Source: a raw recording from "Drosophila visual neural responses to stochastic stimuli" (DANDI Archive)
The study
The authors image neurons of the motion-detection circuit in the optic lobe of living Drosophila during visual stimulation, and alter ion channel expression in single cell types to ask how the timing of excitatory and inhibitory inputs relates to the speed tuning of motion detection.

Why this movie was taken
It is one of many recordings of single cell types, here a female control fly with no manipulation listed (Mi1_GC6f). Mi1 neurons, excitatory medulla inputs to the T4 motion detectors, carry GCaMP6f (brighter when calcium rises), imaged by two-photon microscopy at 930 nm. One greyscale fluorescence panel. The excerpt is raw frames 5431-6210 of 11577, four averaged per movie frame: 195 frames, 0 to 59.69 s, about 0.31 s apart, using the stated 13 Hz rate (the series header says 3 Hz, taken to be an error). Visual stimuli were used in the session, but what was shown during this clip and when is not stored. Stored frames appear already motion-corrected, which can leave black margins and jumps; 84 raw frames shifted by over 8 px were moved back, their lost parts left black. Smoothing 1 px, fixed contrast, gamma 0.9, enlarged 2x; bleaching not corrected. Horizontal stripes or uniform flicker are probably stray stimulus light. Scale not recorded; the picture may be rotated or mirrored. The clip was not chosen for its content and may be uneventful.

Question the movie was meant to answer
How does calcium in Mi1 neurons of a control fly vary over time and from place to place during a visual stimulation session?

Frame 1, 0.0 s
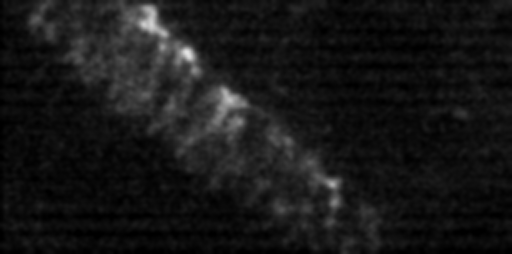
Mi1 neurons repeat once per column across the medulla, so this band is probably a strip of neighbouring columns, each viewing a different point in space. From other work, each Mi1 arborises mainly in layers M1, M5 and M9-10, with its dendrites in M1 and M5 (PMC7655108). Photoreceptors inhibit L1 when light increases and L1 then releases less glutamate, so Mi1 loses inhibition through glutamate-gated chloride channels and depolarises; GABA receptors also contribute, and Mi1 still responds when these glutamate channels are removed from it alone (PMC6845231). Calcium entry at its terminals drives acetylcholine release onto T4 dendrites in M10, supplying a central excitatory input for detecting moving bright edges. Without a channel manipulation, this fly shows the normal version of that signal, and the recording asks how its calcium varies over time and between columns.

At this moment GCaMP6f is brightest in discrete swellings along one margin of the band, with thin neurites running from them into a dimmer, finely textured neuropil, as expected of columnar arbors with compact synaptic varicosities. Which medulla layer this margin represents is uncertain without depth landmarks. The swellings differ in brightness, but one frame cannot separate higher calcium from more indicator, denser membrane or better focus. The neurons therefore show a patchy starting level, not yet a demonstrable response, and the stimulus at this instant is unknown.

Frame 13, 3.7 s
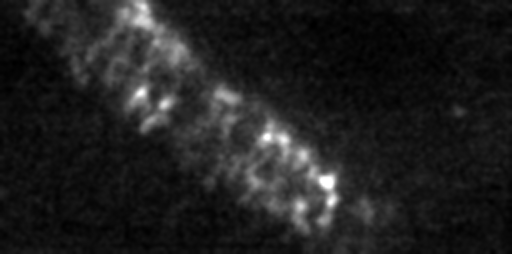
Mi1 columns now show separate calcium transients, as expected if each relays brightening at its own point in space. In the column midway along the band, the marginal swelling and the processes beneath it brighten together from 0.3 s, peak near 1.2 s and fall back by 1.8 s. Its neighbour toward the near end rises with it and peaks at 0.9 s, while the columns toward the far end stay dim. Such a brief rise in two adjacent columns fits cells depolarising as neighbouring points brighten and then clearing their calcium; motion would hardly spare the rest. The far-end swelling follows, brightening about threefold between 1.2 and 2.2 s, so part of the starting patchiness was probably activity.

From 3.1 s a cluster lights up on the opposite margin, and by 3.7 s several neighbouring arbors at the far end are bright across the band's depth. Stripes of stray light, present until then, have gone by 3.7 s, so a change in the display could have recruited these cells together. However, the tissue shifted around 3.1 s and finer processes are now resolved, so a change of focal plane may contribute. What was shown is unknown, and this order does not establish a travelling wave.

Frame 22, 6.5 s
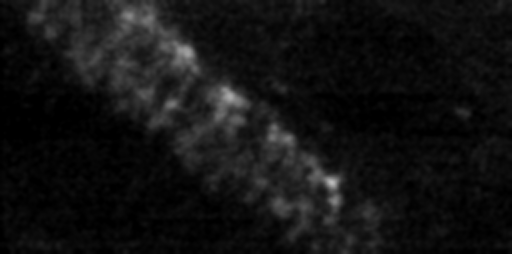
Activity shifts between Mi1 columns, then subsides. The opposite-margin cluster is already much dimmer by 4.3 s, as the midway column lights up from its marginal swelling into the process below. That swap while the far-end arbors stay bright argues for local calcium changes, although a small focal shift could still hide the cluster. The midway column rises again at 5.2 s and is brightest at 5.8 s, when the far-end swelling is low; the far-end swelling then brightens at 6.2 s as the midway column falls. Opposite steps in separate columns fit separate inputs.

GCaMP6f usually decays within a fraction of a second, so activity recurring over more than a second in the midway column probably reflects repeated calcium entry rather than slow dye. Most columns dip together at 4.9 s, recover within a frame or two, and are dim again by 6.5 s. The background light is at its lowest at these same two moments, while the arbors stay sharp. Its fall is smaller than the loss in the swellings, so a shared loss of drive, as if the view darkened, explains the dips better than stray light or focus.

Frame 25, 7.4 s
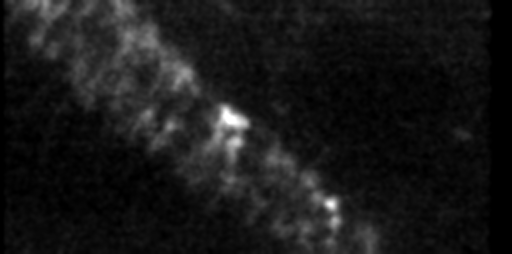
The Mi1 column midway along the band is excited again, about 1.6 s after its last peak. Its marginal swelling brightens slightly at 6.8 s, then strongly by 7.4 s, when a second varicosity and the thin process beneath it also light up toward the middle of the band. Mi1 is thought to signal largely with graded potentials, so depolarisation probably spreads through the arbor and opens calcium channels at several varicosities almost together; any order among them is too fast to resolve here.

The next column toward the far end stays dim, so the strong drive is local. The far-end swelling also brightens and looks crisper at 7.4 s. Tissue movement blurs the arbors at 7.1 s and displaces them at 7.4 s, so refocusing may exaggerate both rises, though it would not easily spare the column between them. The midway column's peaks so far, near 1.2, 4.3, 5.2, 5.8 and 7.4 s, are unevenly spaced, so they give no sign of a regular beat; irregular visual input or spontaneous activity could both produce them.

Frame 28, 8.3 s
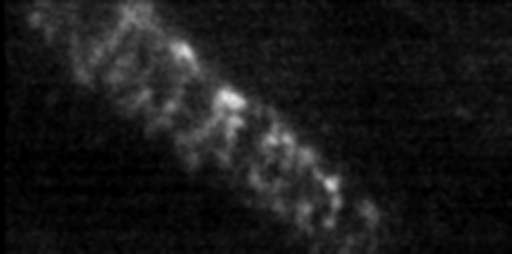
Mi1 activity is probably becoming less concentrated in the midway column. Between the sharp views at 7.4 and 8.3 s, its marginal swelling and second varicosity dim moderately but stay raised, while the flanking columns brighten: the marginal swelling on the near-end side, and paired varicosities in the previously dim column toward the far end. The far-end swelling falls slightly. Opposite changes in neighbouring columns are hard to explain by stray light or bleaching, and fit separate inputs driving each cell. Flanks rising on both sides would not fit a single bright edge sweeping along the band, though flicker or spontaneous activity could produce it.

The timing is uncertain, because tissue movement smears the arbors at 7.7 and 8.0 s, so their low peaks there do not show that calcium fell and rose again. The finer processes resolved at 8.3 s may also reflect a slightly different focal plane, making the flanking rises tentative.

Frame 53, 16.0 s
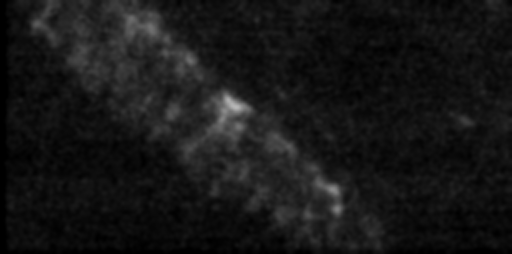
Mi1 columns keep trading activity, and the clearest new event is in a column between the twin-varicosity column and the far end. Its marginal swelling is faint at 9.5 s, about three times brighter at 10.8 s, still high at 11.4 s and dim again by 12.3 s, while the midway column hardly changes during the rise and far-end brightening is smaller. That fits one cell depolarising for about a second as its own point in space brightens, and focus is unlikely to explain a rise seen in several sharp views. The near-side swelling has a separate, earlier rise at 8.9-9.2 s.

At 12.3 s the marginal swellings are low as the tissue softens, yet two varicosities on the opposite margin toward the near end remain bright. The far-end swelling then doubles by 12.6 s, and the midway and twin-varicosity columns are also raised by 13.5 s, when stray-light stripes disappear. Activity dips at 14.2 s and recovers; the far-end swelling is strongest at 15.4 s, and the far-end and twin-varicosity columns have fallen by about half at 16.0 s. The tissue looks similarly soft at 13.5 and 16.0 s, so much of that fall is probably calcium clearing as shared drive ends.

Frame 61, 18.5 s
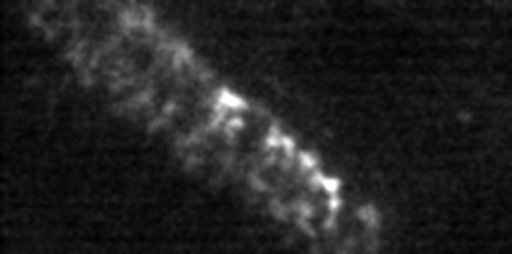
Mi1 columns from midway to the far end are driven again, first partly out of step and then together. The far-end swelling and the column beside it brighten by 16.3 s, while the midway column has barely changed. The midway column is strong at 16.9 s but falls by 17.5 s, after the twin-varicosity column and its far-end-side neighbour have become bright at 17.2 s. By 17.8 s the midway column has recovered and those two have dimmed; at 18.5 s all are bright at once.

Opposite changes in adjacent columns fit separate inputs from neighbouring points in space, and the shared peak suggests that those inputs then coincide, perhaps as a larger area brightens. The near-side swelling rises too but stays much dimmer, so the strongest drive is regional. Stray-light stripes return at 18.5 s after about 5 s without them. They would not selectively brighten swellings, but they suggest that the display changed as the shared peak occurred. The arbors are sharper than at 16.0 s, so focus probably exaggerates the overall rise. The order still shows no consistent sweep along the band.

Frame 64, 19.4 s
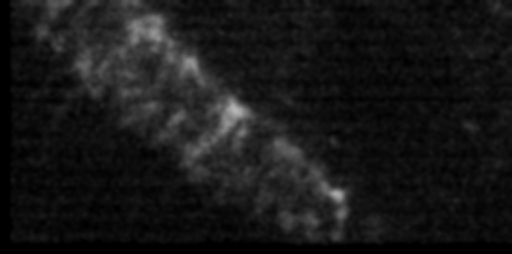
The shared drive to the Mi1 columns from midway to the far end has ended, and their calcium is clearing. By 18.8 s the midway, twin-varicosity and far-end swellings, and the column between the last two, have all dimmed markedly. The individual varicosities are still resolved and near-end columns hold steady, so this first step is hard to blame on defocus, bleaching or lost stray light. A fall within about 0.3 s suits GCaMP6f once calcium entry stops and pumps remove the excess. Renewed glutamate release from L1, as its point in space darkens, could close the calcium channels by hyperpolarising Mi1, but the stimulus is unknown.

The later decline is less certain, because the tissue shifts and softens at 19.1 and 19.4 s. Even so, the column beside the far-end swelling fades almost into the neuropil, while the far-end and midway swellings stay moderately bright, so recovery probably differs between cells. A near-end marginal swelling looks slightly brighter at 19.4 s, possibly through refocusing.

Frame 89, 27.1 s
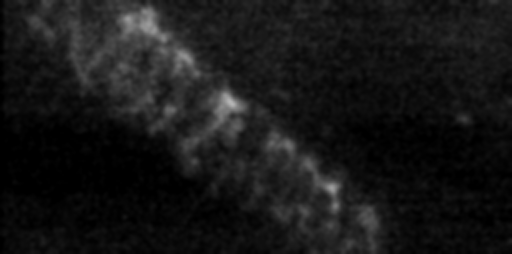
Mi1 columns from midway to the far end go through another round of excitation, again only partly in step. The column beside the far-end swelling recovers, bright at 20.3 s, and then fluctuates. At 22.2 s it peaks together with the twin-varicosity column and the near-side swelling, while the midway and far-end swellings stay moderate, so columns on both sides of the midway one are driven without it. By 23.4 s the midway and far-end columns are both strongly raised. They separate next: at 24.6 s the midway column is high again as the far-end swelling falls, and by 25.2-25.8 s the midway column has dropped while the far end is bright again. Separate local inputs explain these swaps better than stray light or bleaching. By 27.1 s both are low, as calcium clears.

At 24.6 s the second varicosity and a steep process below the midway swelling are bright, but the oblique process seen before and after is not. A focal shift, which also sharpens the near-end arbors then, could cause this; alternatively, the "midway column" may contain overlapping arbors of two cells.

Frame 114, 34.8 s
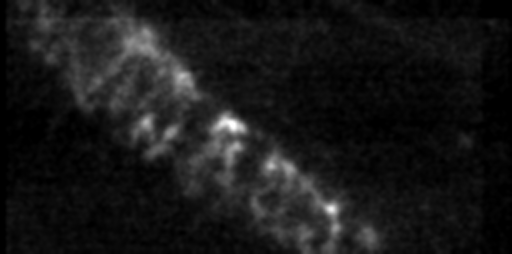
Mi1 columns are excited individually, then an increasing number are active together. At 28.3 s the midway column brightens alone while its neighbours on both sides are dim, so its drive is local. It peaks at 28.6 s, as the twin-varicosity column and its far-end-side neighbour also rise and stray-light stripes reappear, and has dropped by 28.9 s. At 30.5 s the near-side swelling flares with a smaller midway rise; the far-end swelling peaks at 30.8 s as the midway one starts to fade. The midway column is strong again at 32.3 and 33.5 s, with dips between and after, suggesting repeated calcium entry.

The twin-varicosity column is faint until 33.2 s, rises at 33.5 s and stays bright at 34.8 s, as its far-end-side neighbour fades. Separate inputs from adjacent points in space explain this best, although tissue displacement at 34.8 s may exaggerate that last step.

Two opposite-margin varicosities light up by 32.3 s and persist as the near-side marginal swelling peaks at 33.5 s and dims, so they may belong to different cells. The midway column's steep process again outshines its oblique one, keeping overlapping arbors or a focal shift plausible.

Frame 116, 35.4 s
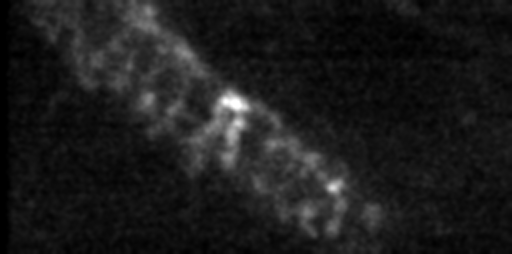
Drive to the Mi1 columns is narrowing onto the midway column, which stays strongly excited as its neighbours lose calcium. By 35.4 s its marginal swelling is at least as bright as at 34.8 s and its steep process is brighter along its length, while the twin-varicosity column, the near-side marginal swelling and the two opposite-margin varicosities have all dimmed. Calcium probably stays high throughout this arbor because entry continues, while pumps clear it from cells whose input has ended. The far-end swelling changes little.

The tissue smears at 35.1 s and has shifted by 35.4 s, so a new focal plane may account for part of this contrast, especially the sharper steep process. The midway swelling now resolves into two lobes, one continuous with the oblique process and the other close above the steep one. That suits two overlapping Mi1 arbors, but one branched arbor would look similar. The stimulus remains unknown.

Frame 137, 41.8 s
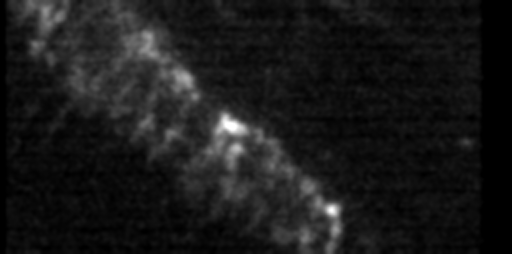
Excitation keeps redistributing among the Mi1 columns, while the midway column is repeatedly driven. At 38.5 s the midway, twin-varicosity and far-end swellings are bright together. Stray-light stripes return at 38.8 s, and by 39.1 s the far-end and twin-varicosity swellings have lost more than half their signal while the midway column is again intense. It stays strong through 40.6 s, brightest at 40.0 s. By 41.2 s it has fallen by half as the far-end swelling brightens, which then peaks at 41.5 s; at 41.8 s the midway column is bright again and the far end lower. Opposite changes between sharp views suggest separate inputs, although smearing at 41.5 s and displacement at 41.8 s limit the last step.

The two opposite-margin varicosities are raised at 36.3 s and fade by 38.8 s.

The second varicosity and steep process follow the midway swelling closely: bright at 37.2, 40.0 and 40.6 s, faint at 36.6 and 41.2 s. Depolarisation therefore probably raises calcium through this arbor as a unit, although focus also affects how sharply the process stands out.

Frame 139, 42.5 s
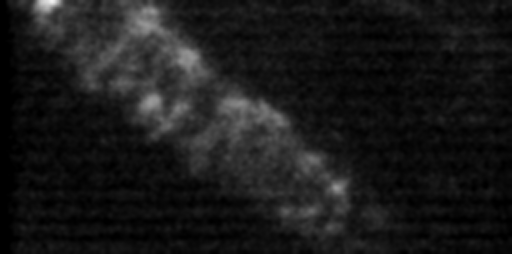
The midway and far-end Mi1 columns lose drive, so calcium entry probably stops and pumps begin clearing the excess. Both marginal swellings drop by about a third from 41.8 to 42.2 s, and the second varicosity below the midway one fades too, while the near-side marginal swelling beyond the midway column brightens. The tissue is displaced by the same amount in both views, and opposite changes on the two sides argue against lost light or bleaching. However, the near-end processes also sharpen at 42.2 s, so a tilt of the tissue through the focal plane could produce part of this contrast.

By 42.5 s that near-side swelling dims as the opposite-margin varicosities brighten, and an arbor beyond the near end is bright too. This repeats an earlier alternation between margins, but it now coincides with a large displacement and softer arbors, so a depth shift could explain it as well as different cells. The midway and far-end swellings stay low, although blur prevents judging how far their calcium has fallen.

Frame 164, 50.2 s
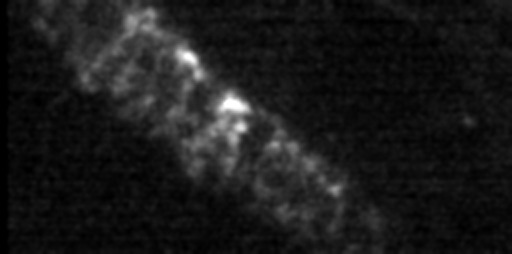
Excitation passes between neighbouring Mi1 columns, then returns strongly to two of them. The two opposite-margin varicosities flare at 42.8-43.1 s, their brightest so far, as the column beside the far-end swelling also brightens. The near-side marginal swelling is raised by 43.7 s and reaches its highest level yet at 44.6 s, with the midway column moderate and the far-end swelling raised. From 45.2 to 45.8 s the near-side cell dims while the midway swelling and its oblique process are bright, so separate inputs probably drive the two cells. Most columns are low by 47.7 s, as expected when calcium entry slackens.

The midway column then recovers strongly after stray-light stripes return at 49.2 s. Its arbor is brightening at 49.5 s, despite blur and displacement, and is intense from swelling to steep process at 49.8 s; by 50.2 s the near-side swelling is intense too. The far-end swelling stays modest, so local depolarisation explains this better than focus, although the tissue has just moved.

At 43.7 s the opposite-margin varicosities and the near-side swelling are bright together, so their earlier alternation was not obligatory.

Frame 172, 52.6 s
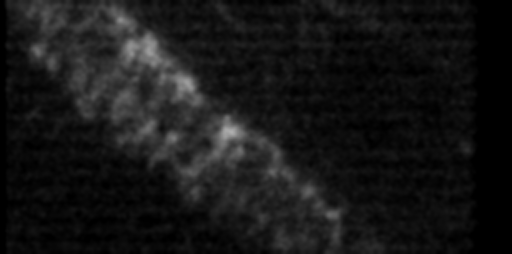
The near-end Mi1 column joins the midway and near-side columns, while the far end is largely spared. The midway and near-side swellings both dip by 50.8 s, just as the near-end swelling and the thin processes crossing the band begin to brighten. All three are then bright together at 51.1 and 51.4 s, so calcium entry has repeated in the first two rather than continued. The near-end rise weakens by 51.7 s while the other two stay high. The twin-varicosity and far-end columns remain modest, so a regional input, perhaps brightening over adjacent points in space, fits better than stray light. Slight refocusing could sharpen the near-end processes.

At 52.0 s the near-side swelling has dropped by about a third and the midway one has begun to fall, while the far-end swelling brightens. The arbors are still sharp then, so calcium is probably clearing on one side as drive moves to the other. The lower levels at 52.3 and 52.6 s are less certain, because the tissue smears and is then strongly displaced, and a depth shift could exaggerate the fall.

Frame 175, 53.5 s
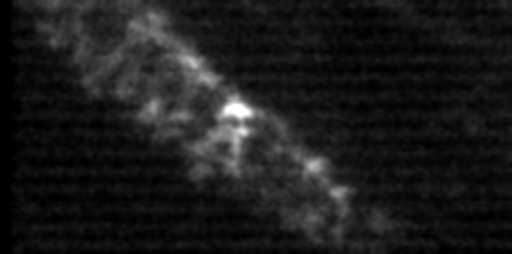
The midway Mi1 column is strongly re-excited, after an apparent lull in which calcium was probably being cleared. At 52.9 s the arbors are sharp again, with fine near-end processes resolved, yet the midway and near-side swellings remain far below their 51.7 s level. A real calcium fall explains this better than blur, although the tissue is still strongly displaced and the plane may have differed.

By 53.5 s the midway marginal swelling is intense, and the second varicosity and steep process beneath it are lit too, consistent with depolarisation spreading through the arbor. The near-side swelling stays modest and the twin-varicosity column fades, while the column beside the far-end swelling brightens moderately. Drive is therefore concentrated in one column, unlike the joint midway and near-side excitation at 51 s, so the two cells probably receive separate inputs. Tissue movement smears the arbors at 53.2 s, hiding the onset, and refocusing may exaggerate the rise.

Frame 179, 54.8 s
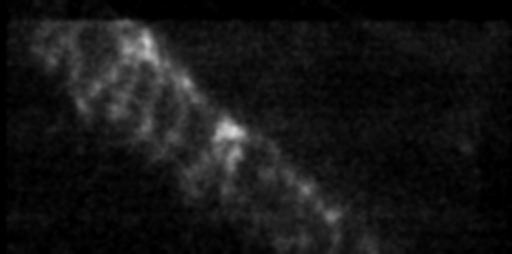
Excitation appears to pass step by step from the midway Mi1 column toward the near end, and then calcium falls. With the midway swelling already intense at 53.5 s, the near-side swelling becomes bright at 53.8 s. The near-end swelling joins at 54.2 s and stays intense at 54.5 s, when a process beneath it is lit and the near-side cell has faded. Neighbouring points in space brightening in turn, as behind a moving edge, could produce this order. However, the far-end swelling and the column beside it also brighten at 53.8 s, so no single sweep explains the whole band, and one sequence could be chance.

Faint stripes, probably stray stimulus light, weaken as these swellings brighten, so such light did not cause the rises. By 54.8 s the near-end swelling is much dimmer and the midway one moderate, consistent with reduced calcium entry and clearance, although tissue displacement and softer arbors probably exaggerate the last drop.

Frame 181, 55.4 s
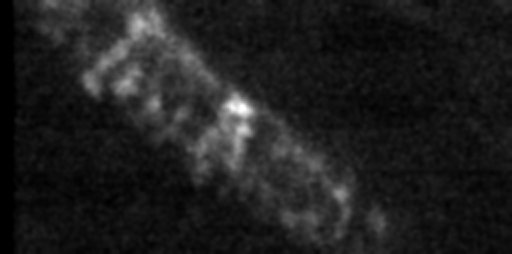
Drive remains concentrated on the midway Mi1 column, which is probably depolarising again while the near-side cell stays at the low level it had already reached. By 55.4 s the midway marginal swelling is intense, and the second varicosity and steep process beneath it are clearly brighter than at 54.8 s, whereas the near-side swelling is a diffuse margin of much the same overall brightness as before. At 55.1 s motion doubles the midway arbor, yet it still far outshines its smeared neighbours, so its calcium was probably already high. Its oblique and steep processes are now lit together, which suits one branched arbor or two co-active cells.

Near-end calcium is harder to read. The near-end swelling stays moderate while an oblique process and several opposite-margin varicosities stand out. As the tissue has shifted and a curved far-end process has also appeared, a new focal plane explains these changes at least as well as fresh excitation, and may exaggerate the midway rise.

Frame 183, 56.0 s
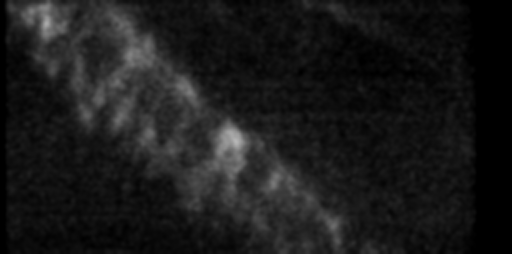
The midway Mi1 column is probably losing its strong drive, so calcium entry slackens and pumps begin to lower calcium. Its arbor still outshines every neighbour at 55.7 s, although movement distorts it then, so the apparent shift of the peak to a deeper varicosity need not mean that calcium moved within the cell. By 56.0 s its marginal swelling is broader and clearly dimmer, and the second varicosity and steep process beneath have faded too, as expected if the whole arbor is repolarising.

The neighbouring columns do not replace it: the near-side and twin-varicosity columns are about as bright as at 55.4 s, and the far-end swelling is dimmer. The near-side margin looks more compact, but without a gain in signal this is better explained by focus than by excitation. The tissue is strongly displaced, so a depth shift could exaggerate the midway fall. The bright arbor beyond the near end was mostly out of view before, so its recent activity cannot be judged.

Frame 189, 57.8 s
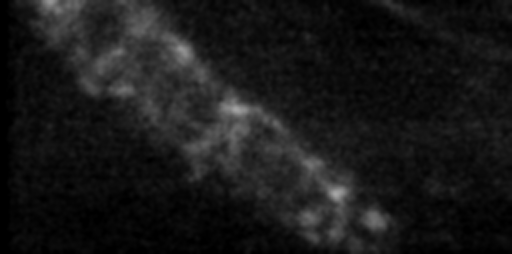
Most Mi1 columns in the band look dim together, so a widespread loss of drive is possible but cannot be separated from a change of plane. The midway swelling drops further by 56.3 s and is at about half its 56.0 s level at 56.6 and 56.9 s, when the near-side, twin-varicosity and far-end columns are low as well. Fine near-end processes are crisp then, so blur is not the cause, yet the tissue is displaced most at these moments and a fibre outside the band appears, showing that a different depth is in view. That change also explains the near-end process and opposite-margin varicosities standing out at 56.3 s better than new excitation.

The arbor beyond the near end brightens up to 56.9 s while similarly displaced, which suggests calcium entry, then dims as the tissue returns and carries it out of view. A varicosity beyond the far-end swelling is intense at 57.2 s, then dims by 57.5 s as the far-end swelling flares. The displacement is nearly the same in those two views, so this swap suggests separate inputs, though one step cannot show direction. The midway and near-side swellings recover moderately by 57.8 s, partly through refocusing.

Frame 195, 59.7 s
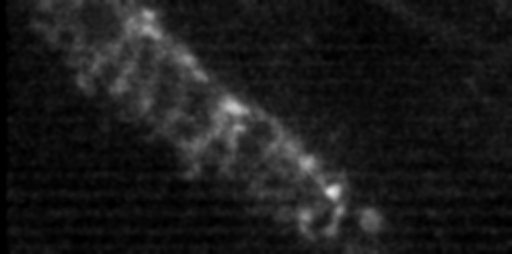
The far-end Mi1 column is probably excited, loses drive and is excited again, while the midway column keeps moderate calcium. Its swelling is intense at 58.2 s, about half as bright at 59.4 s and bright again at 59.7 s; these are the sharper views, so the swing is not just blur. From 59.4 to 59.7 s the midway swelling barely changes, while the varicosity beyond the far end brightens with the far-end swelling and the column beside it stays raised. Separate inputs to different parts of the band explain this better than stray stimulus light, whose stripes are present in both views. A thin process arching from the midway column toward the far end fades over the same step, so a small depth shift could contribute.

The broad brightening at 58.2 s coincides with crisp arbors, and the far-end collapse at 58.8 and 59.1 s with smearing, so neither clearly reports calcium. The arbor beyond the near end fades at 58.2 s, returns at 58.8-59.1 s and fades again, but it does so as the tissue slides into and out of view, so these changes say little about its calcium.

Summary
Mi1 neurons carry brightness increases from each point in space to T4 motion detectors. From other work, light reduces L1's glutamate release, which frees Mi1 from inhibition, with GABA receptors also contributing (PMC6845231); Mi1 depolarises, calcium enters its terminals and acetylcholine is released. Here GCaMP6f reports that calcium across a strip of probable columns.

Activity was patchy and kept redistributing. The midway and near-side columns rose together near 1 s; far-end arbors were bright by 3.7 s. Midway, twin-varicosity and far-end columns were high together at 18.5 s and dimmed within about 0.3 s, as expected when entry stops and pumps clear calcium. At 39.1 s the far end had collapsed while the midway column was intense, and by 41.2-41.5 s that was reversed. The near-side column peaked at 44.6 s. The midway column was intense at 49.8 s, shared activity with the near-side and near-end columns at 51.1-51.4 s, and led a step-by-step sequence toward the near end at 53.5-54.5 s. By 59.7 s the far-end swelling was brightest. Tissue movement repeatedly changed which processes were in focus, most of all after 55 s.

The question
The movie answers this partly. Over time, Mi1 calcium rises and falls repeatedly, mostly within about 0.3 to 1 s. The midway level shows little trend; the twin-varicosity and far-end signals decline somewhat over the minute, and a slow change of depth, bleaching or less drive could each cause that. From place to place, nearby columns tend to rise together and distant ones do not: the midway and far-end swellings are essentially uncorrelated. The midway swelling is brightest in just over half of the well-aligned frames, but relative to its own mean it varies no more than the others, so its dominance may reflect indicator or membrane rather than more activity.

The stimulus is not recorded, yet stray light gives a partial clock. Stripes come and go about every 5 s, a cycle of about 10 s. In all six cycles the far-end swelling and the arbor beyond it are dimmer with stripes than without, by about 20% and 40% on average, while the near-side swelling is brighter with stripes in five. Between striped periods the background flickers irregularly, and mean calcium across the columns rises with it and remains raised about 0.3 s later. Leaked light alone cannot produce that delayed part, so some of the activity is probably visually driven. Which image caused any single transient remains unknown. Focal shifts leave amplitudes uncertain, and a single control fly shows nothing about channel manipulation.

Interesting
First, the link to the stray-light cycle differs along the band, strongest at the far end and weak in the midway column. Far-end cells may view a part of the screen that changes more between the two conditions, or they may simply be less affected by tissue movement. I am fairly confident of the link, not of its cause. Mapping receptive fields with the stimulus times recorded would test it.

Second, separate columns sometimes change in opposite directions, as at 24.6-25.8, 38.8-39.1 and 40.6-41.2 s. Separate inputs are enough to explain this, but lateral inhibition could sharpen the contrast. I am moderately confident in the swaps and unsure of inhibition. Stimulating one column, then its neighbour, while blocking inhibitory transmission would test it.

Third, the midway swelling, its second varicosity and its steep process rise and fall almost as one, whereas its oblique process follows them only loosely. The first three probably belong to one Mi1 arbor, and the oblique process may belong to another cell, though focus is an alternative. Labelling single Mi1 cells, with fast volumetric imaging and a stable second fluorophore, could decide.

